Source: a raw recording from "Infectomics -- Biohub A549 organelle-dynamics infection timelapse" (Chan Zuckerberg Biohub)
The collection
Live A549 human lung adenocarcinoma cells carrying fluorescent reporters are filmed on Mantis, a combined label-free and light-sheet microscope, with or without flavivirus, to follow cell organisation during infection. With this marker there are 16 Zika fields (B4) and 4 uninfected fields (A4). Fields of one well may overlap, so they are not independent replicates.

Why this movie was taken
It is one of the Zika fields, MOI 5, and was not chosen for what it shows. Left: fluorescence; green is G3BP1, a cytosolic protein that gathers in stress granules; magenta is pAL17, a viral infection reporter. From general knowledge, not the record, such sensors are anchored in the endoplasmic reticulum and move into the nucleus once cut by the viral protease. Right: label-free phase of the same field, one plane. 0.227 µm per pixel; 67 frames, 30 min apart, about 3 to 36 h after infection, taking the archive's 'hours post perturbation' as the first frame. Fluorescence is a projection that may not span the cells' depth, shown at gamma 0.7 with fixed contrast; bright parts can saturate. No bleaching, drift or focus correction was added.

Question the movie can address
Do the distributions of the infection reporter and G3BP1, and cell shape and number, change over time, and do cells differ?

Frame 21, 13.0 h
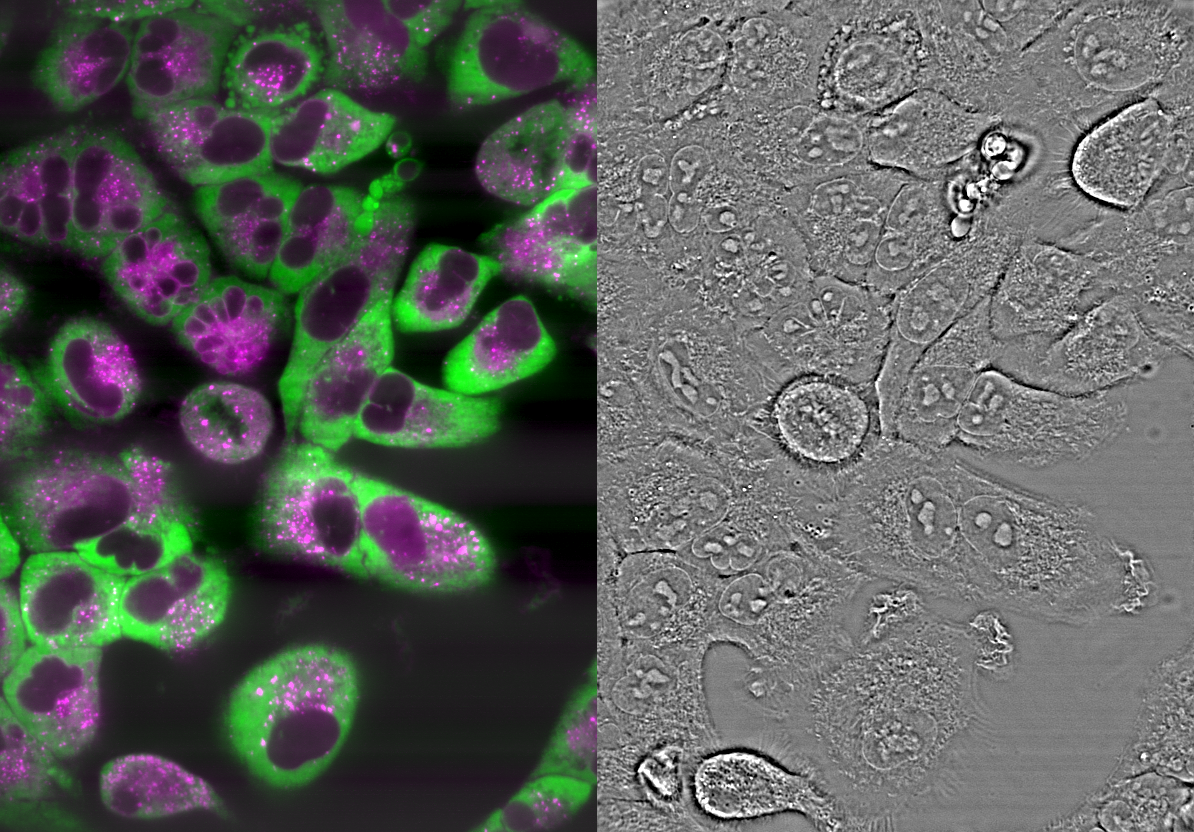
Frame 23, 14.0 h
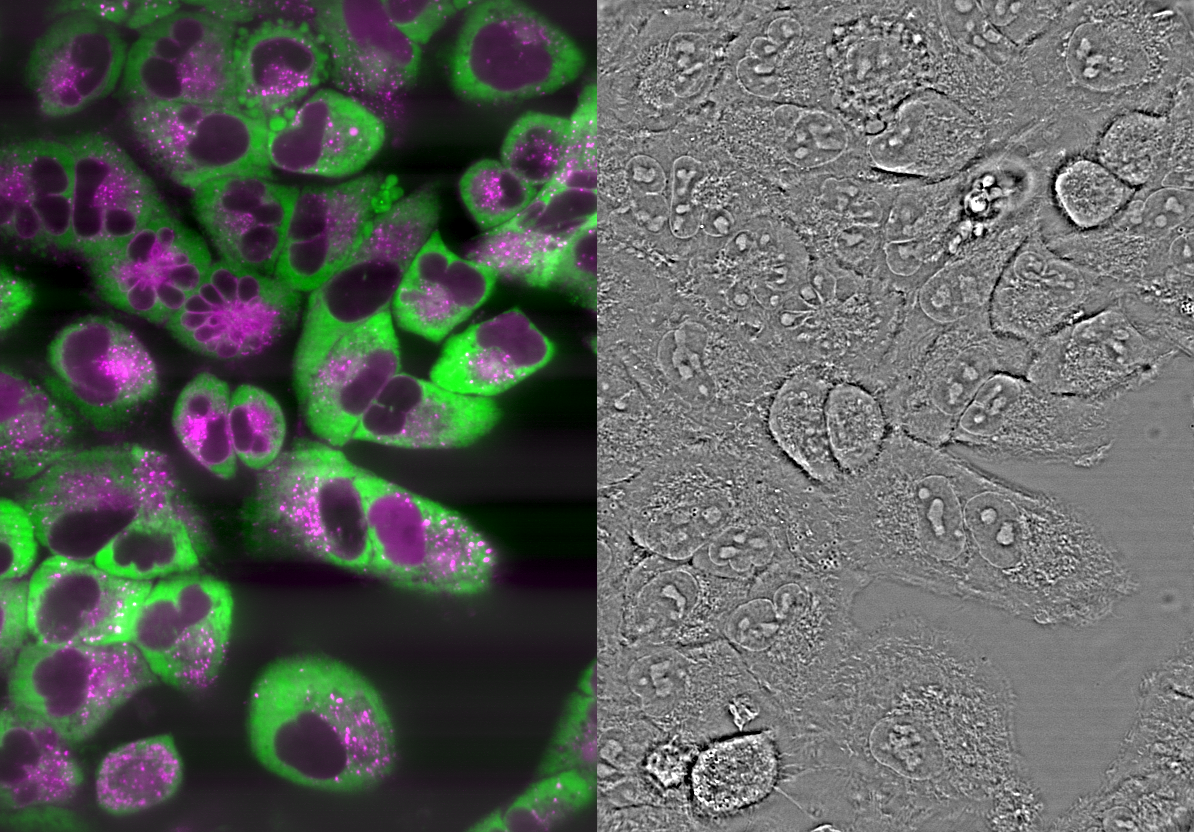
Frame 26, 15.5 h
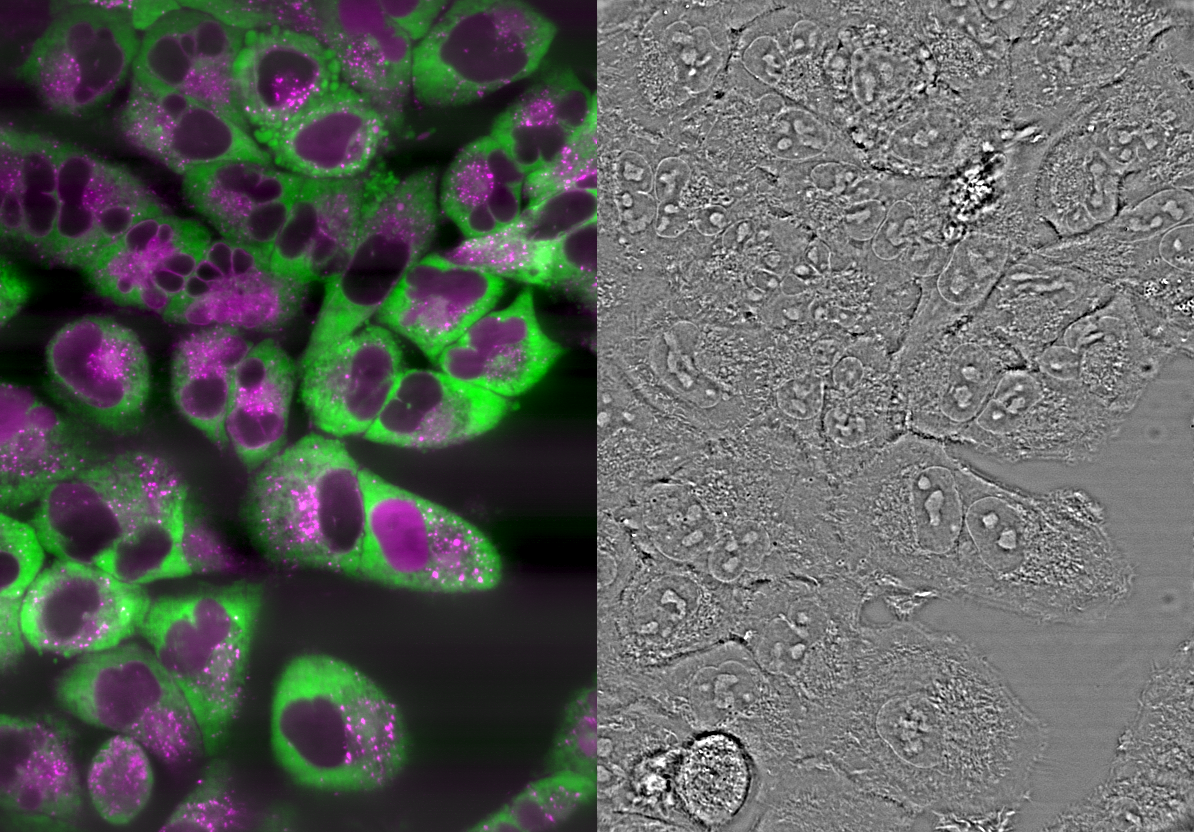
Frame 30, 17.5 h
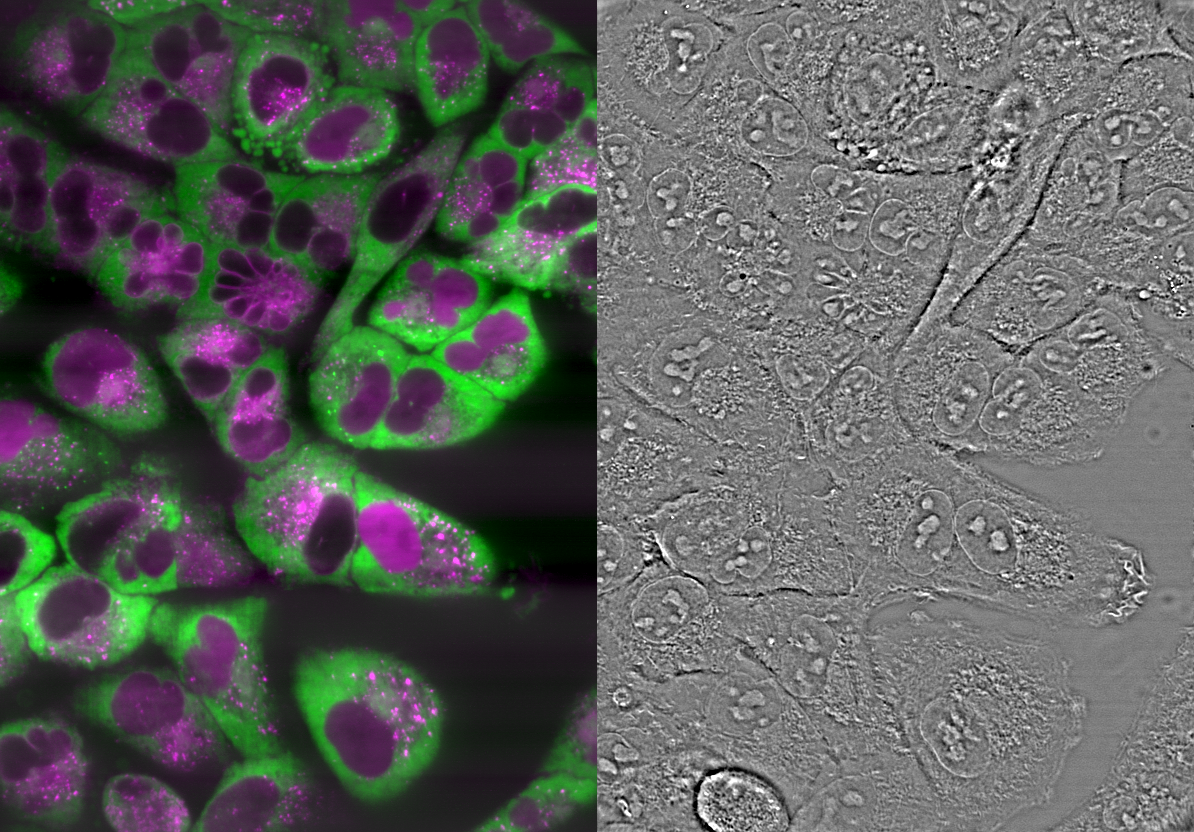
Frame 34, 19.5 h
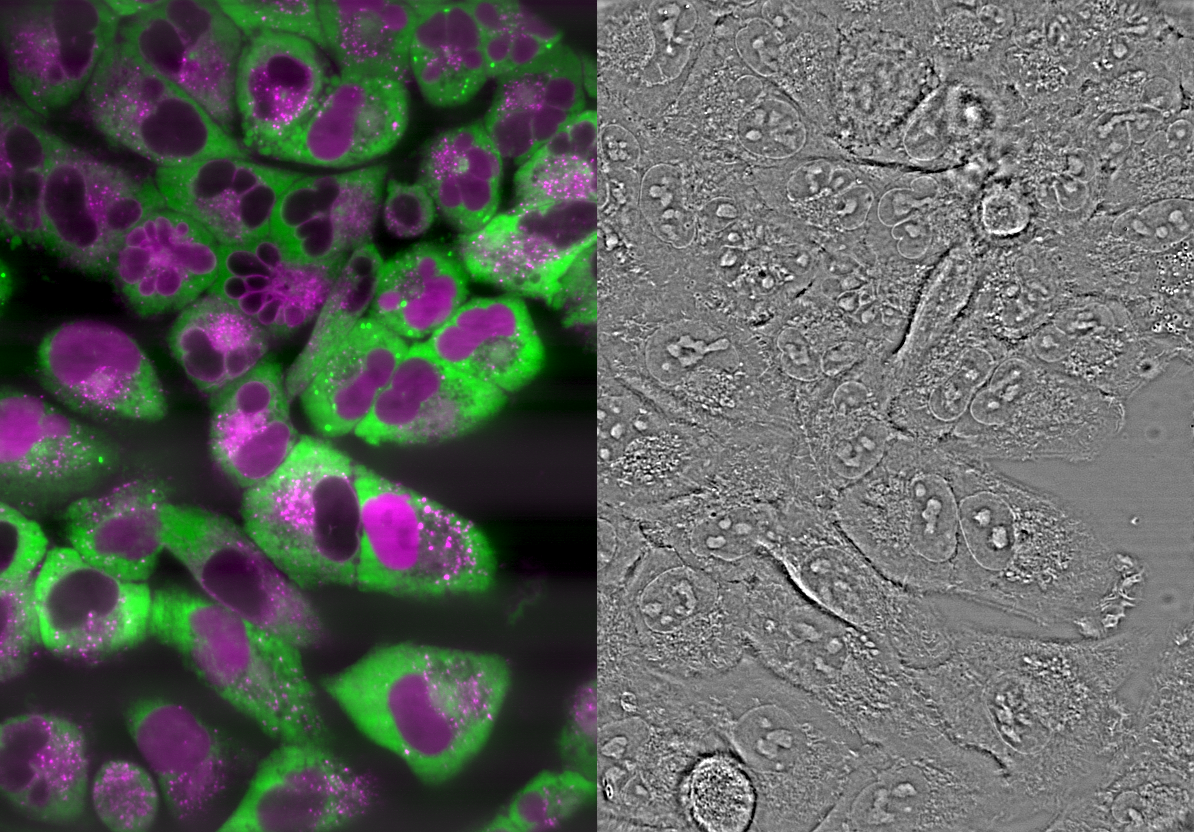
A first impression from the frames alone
Uncleaved reporter clusters may deform nuclei, and cleavage may relax them. Seen: nuclei bend, split or fan around bright juxtanuclear reporter clusters. In the central-left daughters, separate lobes surround a bright cluster at 15 h. As nuclear reporter rises and the cluster fades, they become compact, bilobed or kidney-shaped nuclei by about 28-36 h. The reporter-negative fan stays strongly lobed to the end. Known: overexpressed ER-anchored proteins that associate weakly can stack or cluster ER. Inference: the sensor itself may build a membrane mass that moulds the nucleus, and the protease may remove the link holding it. If so, the reporter line changes the cell it reports on. Against this, some filled nuclei at lower left stay lobed.

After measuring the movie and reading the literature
Lobed nuclei need neither virus nor sensor cutting
Nuclei in this reporter line are often lobed around a cluster of sensor, but this also happens without virus, and some lobed nuclei become compact without the sensor being cut while others stay lobed after it has been cut.

The decisive tests (parental A549, uncleavable sensor, protease alone, electron microscopy) cannot be run on these data, and a population measurement of solidity failed. The conclusions rest on a few cells followed by eye and measured with hand-placed seeds.

The first reader proposed that uncut sensor builds a membrane mass that moulds the nucleus and that Zika protease relaxes it. The description is partly right. Both daughters of the 13-14 h division start with separate lobes around a cluster and draw together as sensor enters the nucleus: upper solidity 0.66-0.69 to 0.96-0.98, lower about 0.5 to 0.83-0.92. In them, cleavage cannot be separated from time since mitosis, and the change from dark to filled contrast favours higher solidity.

Other cells do not follow the rule. Of four filled cells, only one became fully compact, and not lastingly. The apparent sister of the fan (inferred from the joined pair at frames 1-7) filled and remained lobed or ring-shaped. The fan itself lost most of its bright signal and stayed lobed, although lost signal may be bleaching or turnover rather than lost membrane.

Uninfected wells show the same lobing in 2 of 2 movies. Three uninfected cells became compact with no nuclear sensor, one measured (0.78 to 0.96) and two by eye. Others did not: one sister stayed lobed for 17 h, a four-lobed cell for about 24 h, one re-indented and one kept a small lobe. So rounding is variable, and neither virus nor cleavage is required for it.

Lobes or curved nuclei appeared soon after 5 of 7 readable divisions, which suggests that mitotic exit often sets the shape. But two divisions gave smooth nuclei, and in two of the five the mother was already indented or lobed, so this timing claim is only moderately likely. A few cells with almost no visible sensor are bilobed; at least two others are smooth. A sensor mass is thus unlikely to be needed for mild lobing; whether high expression worsens it is untested.

Projection could make lobes appear to merge in any single cell but not keep them apart for many hours. The nearest paper opened, PMC7773337, links membrane left on mitotic chromatin to abnormal post-mitotic nuclei; Jaw1 work (PMC7804115) found stacked ER without a dominant negative effect on nuclear shape. The record is silent. Left as new is a caution: in this line, nuclear lobing should not be read as an effect of infection or cleavage without sensor-free controls.

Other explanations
(a) Sensor mass moulds the interphase nucleus and its cleavage relaxes it (first reader): about 12%. For: 2 of 2 daughters become more compact as reporter enters; kidney-cell solidity rises slightly. Against: fan sister fills and stays lobed; fan loses its bright cluster and stays lobed; 3 uninfected cells round without cleavage; Jaw1-deltaN OSER reported without dominant negative effect on nuclear shape. In the daughters, cleavage is confounded with time since mitosis. Needs an uncleavable sensor: cannot be run.
(b) High sensor expression worsens lobing at mitotic exit through membrane left at poles or chromosomes: about 20%. For: clusters lie in the crook of new nuclei; the extreme fans seen were reporter-bright; membrane-chromatin tethering perturbs post-mitotic nuclei. Against: some near-reporter-free cells are bilobed. Needs parental cells or an expression series: cannot be run.
(c) Late notch in filled cells is made by viral replication membranes: about 50%, for that feature only. For: the notch faces a reporter-poor zone; a juxtanuclear replication compartment is known. Against: the kidney cell was notched before filling, and uninfected nuclei are notched. No viral marker.
(d) Projection: lobes can overlap as a cell turns or flattens, so apparent merging in any single cell, including the measured ones, may be partly projection. It does not explain separate lobes lasting many hours.
(e) Contrast switch: dark lobes are measured before filling and bright ones after, with different thresholds, so glare can close gaps and raise solidity. This biases towards the first reader's claim.

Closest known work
Nearest opened: PMC7773337 (Torsin/LAP1; passages). LAP1B overexpression stops membrane leaving mitotic chromatin and gives aberrant post-mitotic nuclear shape; it cites a synthetic membrane-chromatin tether (Champion et al. 2019, not opened). Same: abnormal nuclei after mitosis with an overexpressed membrane protein. Differs: named inner nuclear membrane protein, HeLa, no virus, no cleavable sensor; other INM proteins did not do it. Left as new: only that lobed nuclei occur in this A549 sensor line with and without Zika, a caution for users.
PMC9640912 (FlavER; passages) and PMC12336820 (follow-up; passages): ER-anchored, cleavable, NLS sensors. Differs: dengue, U2OS; passages retrieved report no lobing.
PMC7804115 (Jaw1 OSER; passages): stacked ER on the nuclear envelope without dominant negative effect on nuclear shape.
PMC5915449 (Zika EM; abstract and passages): perinuclear factory; no nuclear-shape test in the passages.
PMC7381349, PMC10766649 (passages): no matching nuclear-shape result in the passages.
PMC13517270 (abstract opening only): replication compartment beside the nucleus.

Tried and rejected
Automatic segmentation by G3BP1 exclusion missed filled and crowded nuclei and included gaps. Two seeded versions leaked or crashed; a check is used, with bad masks named. Fixed-box magenta for the fan sisters discarded, as the right sister leaves the box; the tracked disc replaces it, though it includes neighbours. Lobe counts inconsistent, discarded. Cluster loss as proof of cleavage rejected: it also falls in uninfected C1 (0.76 to 0.25), so bleaching, dilution or turnover suffice; hence the fan's loss of cluster also does not prove loss of membrane mass. Division tally is by eye, unblinded, from every-second-frame sheets and not exhaustive; other divisions were too small or crowded to score.

